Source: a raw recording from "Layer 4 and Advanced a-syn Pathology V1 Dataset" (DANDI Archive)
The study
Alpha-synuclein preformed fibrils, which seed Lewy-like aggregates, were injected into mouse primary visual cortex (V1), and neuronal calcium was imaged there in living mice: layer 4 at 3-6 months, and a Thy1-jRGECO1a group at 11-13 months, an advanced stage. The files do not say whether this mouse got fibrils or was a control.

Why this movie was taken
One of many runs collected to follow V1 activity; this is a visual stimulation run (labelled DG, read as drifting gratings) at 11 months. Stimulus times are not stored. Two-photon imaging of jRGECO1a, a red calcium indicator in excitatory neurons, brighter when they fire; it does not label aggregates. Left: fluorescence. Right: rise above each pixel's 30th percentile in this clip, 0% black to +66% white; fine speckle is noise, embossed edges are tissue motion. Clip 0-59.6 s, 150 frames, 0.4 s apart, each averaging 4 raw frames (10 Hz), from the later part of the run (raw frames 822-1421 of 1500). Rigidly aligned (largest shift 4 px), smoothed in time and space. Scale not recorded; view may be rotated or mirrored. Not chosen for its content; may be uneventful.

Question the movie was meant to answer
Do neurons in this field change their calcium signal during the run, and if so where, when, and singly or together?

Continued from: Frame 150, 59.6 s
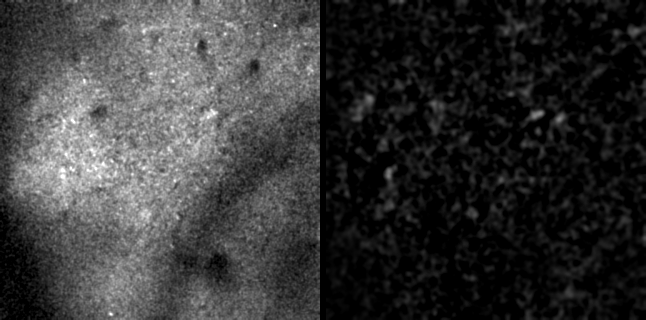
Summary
Excitatory neurons in mouse V1 take in calcium through voltage-gated channels when they spike, and jRGECO1a brightens. As firing stops and calcium is cleared, it dims. Over this minute most neurons stayed near baseline while a few signalled in staggered turns, around 8-12 s and 29-31 s for example. The ringed soma's group was probably active together at 17, 23-26, 31-32 and 40.8-41.2 s, though its members often faded separately and in no fixed order. Activity spread widely at 32.8-34.8 s, when about 20-24 of 69 other sites were raised, and again at 56.8-57.2 s. A neuron at the inner edge of the bright neuropil burst at 35.6-36.4 s, having also fired near 8.4 s. Five scattered sites overlapped at 44.4 s. After a lull near 47.6 s, a cell beside an upper vessel gap fired alone at 48.8-49.2 s. One central neuron was active near 51 and 54.4 s, and a different one beside it at 57.2-57.6 s. By 59.6 s only sparse, weak signals remained. Beneath this, the diffuse neuropil signal swelled about every 4 s from 2.4 to 54.6 s. The tissue plane clearly shifted only near 7.2-8, 43 and 55.4 s.

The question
Yes: individual neurons change their calcium signal, scattered across the field, mostly singly and in sequence. The cleanest single-cell changes came at low haze, at 36.0-36.4 and 49.2 s. Local co-activity around the ringed soma is probable, best supported at 24.8-25.2, 31.2-32.0 and 40.8-41.2 s. Scattered co-activity is best at 44.4 s. Two broader, partial activations at 32.8-34.8 and 56.8-57.2 s are probably real, since the fine structure of the tissue was largely kept; most sites still did not join. The neuropil changed together, roughly every 4 s, and its rises did not coincide with plane shifts. Tuning to gratings and effects of pathology cannot be judged without stimulus times and treatment identity.

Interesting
1. The roughly 4 s neuropil rhythm appears in two of the three other grating runs examined and in neither of two spontaneous runs, so it is probably stimulus-driven. Some swells came with hardly any soma active. In mouse V1, neuropil responds to gratings more reliably than nearby somata (PMC5519560). I am moderately sure of the rhythm here, less of its cause; stimulus times would test it.

2. The ringed soma and its compact neighbours were repeatedly raised together, and some signals lasted far beyond the indicator's half-decay of about 0.1-0.2 s (PMC6181368): the soma for about 5 s from 30.8 s, the spot below it for over 3 s from 54.0 s. Shared sustained drive or raised excitability could explain this, or one cell with its dendrites. Volumetric imaging and targeted electrophysiology, compared between fibril and control mice, would separate these.

3. Tiny points at the lower and upper margins stay bright without rising with the haze. They could be lipofuscin or indicator trapped in lysosomes: jRGECO1a puncta co-localise with a lysosomal marker (PMC4846379). This is a guess. Spectral imaging, unlabelled age-matched mice and lysosomal staining would test it.

